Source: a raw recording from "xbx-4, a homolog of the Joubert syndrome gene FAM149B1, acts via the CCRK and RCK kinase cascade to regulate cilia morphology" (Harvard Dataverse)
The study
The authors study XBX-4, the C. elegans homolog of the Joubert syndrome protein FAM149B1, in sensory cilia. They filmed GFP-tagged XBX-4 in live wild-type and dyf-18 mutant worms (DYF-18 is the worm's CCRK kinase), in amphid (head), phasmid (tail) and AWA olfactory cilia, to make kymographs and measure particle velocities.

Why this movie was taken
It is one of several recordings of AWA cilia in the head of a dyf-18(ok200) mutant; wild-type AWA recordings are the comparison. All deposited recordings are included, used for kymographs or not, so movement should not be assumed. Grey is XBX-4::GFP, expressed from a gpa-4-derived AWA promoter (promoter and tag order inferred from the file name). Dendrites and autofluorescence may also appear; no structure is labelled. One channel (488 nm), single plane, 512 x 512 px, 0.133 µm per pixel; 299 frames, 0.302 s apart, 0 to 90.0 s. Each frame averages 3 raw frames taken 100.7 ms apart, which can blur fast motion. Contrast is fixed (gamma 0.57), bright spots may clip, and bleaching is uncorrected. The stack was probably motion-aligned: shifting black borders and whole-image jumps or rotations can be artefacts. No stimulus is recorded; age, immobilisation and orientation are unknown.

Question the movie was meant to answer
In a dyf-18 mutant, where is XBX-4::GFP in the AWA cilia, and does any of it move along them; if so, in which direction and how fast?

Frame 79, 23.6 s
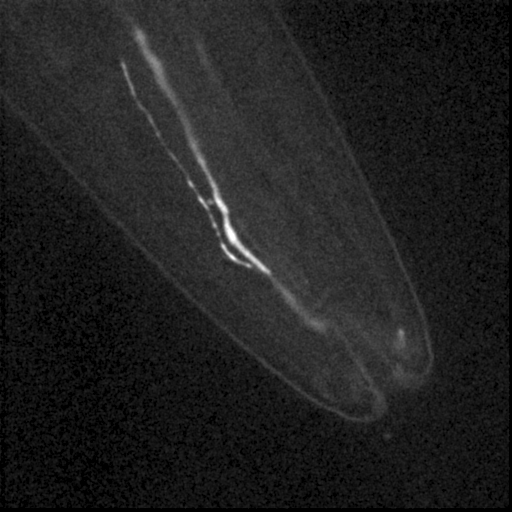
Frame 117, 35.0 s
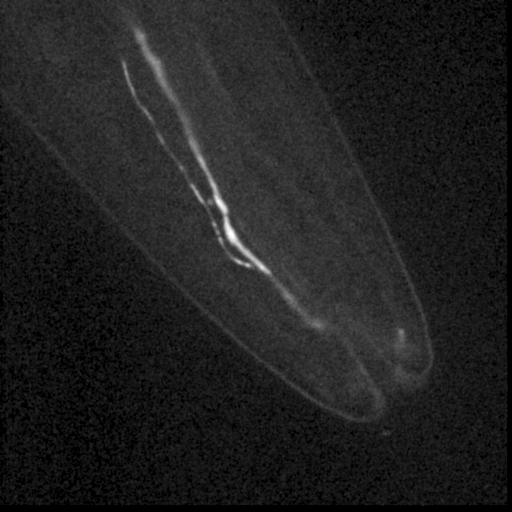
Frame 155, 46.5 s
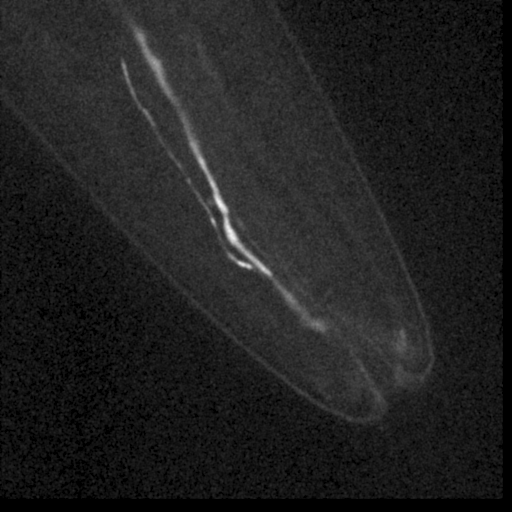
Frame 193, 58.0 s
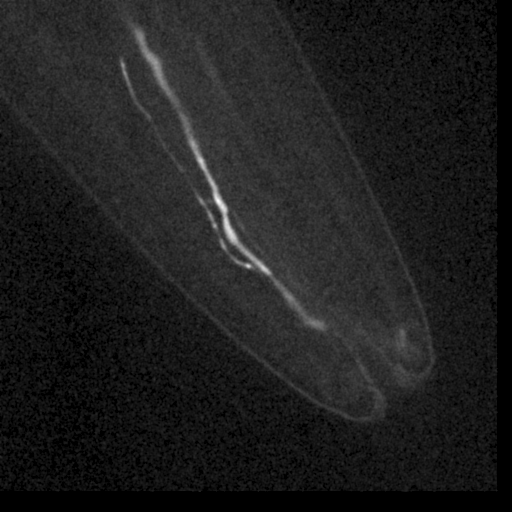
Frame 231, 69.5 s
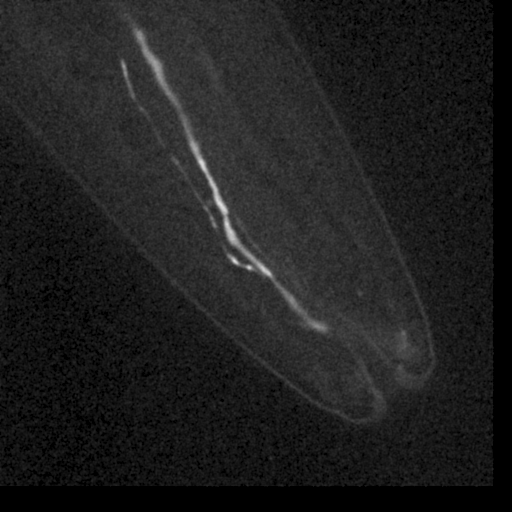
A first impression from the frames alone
Return of XBX-4 is unusually fast, about 2.5-2.8 µm/s. Seen: narrow faint tracks run toward the bend at about 2.5-2.8 µm/s, most clearly at 34-47 s and 51-62 s, and similar values occur earlier. The cited worm values are 1.1-1.7 µm/s. The return is about 2-3 times faster than the outward trains in the same process, and this ratio does not depend on pixel calibration. Any slope of the process in depth makes the measured speeds underestimates. Inference: dynein-2 may run faster in AWA, on altered microtubules without DYF-18, or when trains are small. This movie cannot separate cell type, genotype and train size.

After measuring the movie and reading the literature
Ciliary return traffic runs fast in one worm
In one nerve-cell ending of one worm lacking the DYF-18 kinase, the ciliary protein XBX-4 moves out at ordinary speed but comes back at about 2.6 micrometres per second, faster than the worm return speeds I could find in print; whether the mutation causes this is untested.

The decisive test, return speed in wild-type AWA, could not be made, because neither of two wild-type movies shows readable trains. What follows rests on one process in one dyf-18 animal.

A worm cilium is built by trains that kinesin carries out and dynein-2 brings back. Published outward speeds are about 0.75 then 1.2 um/s; published returns are 1.1-1.35 um/s (PMC3112216) or about 1.7 um/s (PMC5331336). The first reader claimed that XBX-4 in this recurved AWA process returns at 2.5-2.8 um/s.

The pixels bear this out. Bright trains creep from the bend and speed up, from 0.7-0.9 to about 1.1 um/s. They turn about 26 um away, and narrow faint tracks run back. Ten of ten refined tracks lie at 2.48-2.74 um/s (mean 2.60). Their seeds constrain them, so the true spread is wider: an unrefined search gives 2.0-2.8 with median 2.64. An autocorrelation without chosen tracks peaks at 2.6, 2.7 and 2.5 um/s in the three thirds of the movie, is negative at 1.4, and exceeds all 60 surrogates. The same speed appears before the window named. A few other return tracks have kinks, so steadiness is not universal.

Could processing produce this? Averaging three raw frames smears a fast train along its path but does not tilt its track; alignment cannot move neighbouring trains in opposite directions; a single plane can only shorten a tilted path and so underestimate speed; frames after the alignment jumps were excluded. Outward trains here run at ordinary speed, which argues against a wrong pixel size, wrong clock or warm stage, although two sister movies run somewhat fast outward (1.3-1.5 um/s).

Other movies do not settle it. Of three other dyf-18 movies, two show clear outward trains, but the return peak in 021 (2.7 um/s) comes from one third of that movie, 019 gives an unstable 2.1, and 033 gives no clear ridge. So 0 of 5 movies repeat the speed securely. Other processes in this field show no clear trains.

Seen: fast return in this process. Inferred: that the process is a cilium and dynein-2 the motor; there is no marker. Untested: mutation, cell type, length, temperature. Small train size gains no support from brightness (n=10).

Nearest known is PMC5331336; what remains new is a return about 1.5 times faster, in AWA. The source paper could not be opened, and its record says AWA velocities were measured, so the authors may already report it.

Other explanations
1. Calibration or temperature: scales both directions. For: outward speed in two sister dyf-18 movies is 1.3-1.5 um/s, somewhat above the published 1.2. Against: in this movie outward speeds are 0.7-1.15. Sole cause about 10%; a contribution is possible.
2. Aliasing of slower trains: tracks are isolated and move about 6 px per frame over 20 um or more. Under 2%.
3. Alignment or body movement: opposite movements coexist in one process. Under 1%.
4. Not a cilium (dendritic or periciliary branch with dynein-1 carriers): two-phase outward speed and turnaround argue against it; no marker. About 10-15%.
5. Wild-type AWA has the same speed, so no mutant effect: untested, about 50%.
6. One unusual animal or cilium: not excluded, since no other movie repeats it securely.
7. Different literature conditions (marker, age, anaesthetic, slope fitting): not excluded. Depth tilt would only make true speeds higher.

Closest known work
Nearest: PMC5331336 (opened at passages): IFT-dynein trains in wild-type worm cilia at about 1.7 um/s, near constant along proximal and distal segments. Same: steady return, faster than outward. New here: about 1.5 times faster, in an AWA process of a dyf-18 mutant, with XBX-4 as marker, in one animal.
PMC3112216 (opened at passages): retrograde 1.11-1.35, anterograde 0.75-0.79 then 1.19-1.25 um/s. Similar outward speeds; return half as fast.
PMC11593760 (opened at passages): OSM-6 in the AWA stalk; supplementary table titled anterograde only; movement in thin branches very rare. No AWA return speed seen.
PMC9391949 (opened at passages): dyf-18 loss elongates cilia and alters AWA shape; no velocities in the passages.
PMC3555793 (opened whole): MOK or MRK knockdown in mammalian cells leaves retrograde speed unchanged; this goes against a kinase effect on return.
PMC11043347 (opened at passages): entry kinetics.
Not openable: PMC6486403, Maurya et al. 2019, which may hold relevant AWA data.

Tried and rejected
- The variance-spectrum method gave peaks at or near the search edge (4-5 um/s) in several wild-type and other paths; discarded as having no speed-resolved peak.
- The brighter process and thin branch of this same movie gave no clear moving trains, so the finding is limited to one of the processes in view.
- Other movies: return peaks unstable between thirds in 021 and 019; 019 hook peaks at 1.0.
- Injection control (1 SD tracks): in the main movie a 1.4 um/s injection gave a secondary bump but the top peak stayed at 2.6; in 021, 019 process and both wild-type movies injections were recovered at 1.4 and 2.6-2.8; in the short 019 hook the 2.6 injection was missed, so that hook is uninformative. Wild-type absence is not evidence, as outward trains were not clear either.
- Speed-brightness relation: none.
- One search could not be run, as the search limit was reached; the literature check is incomplete.

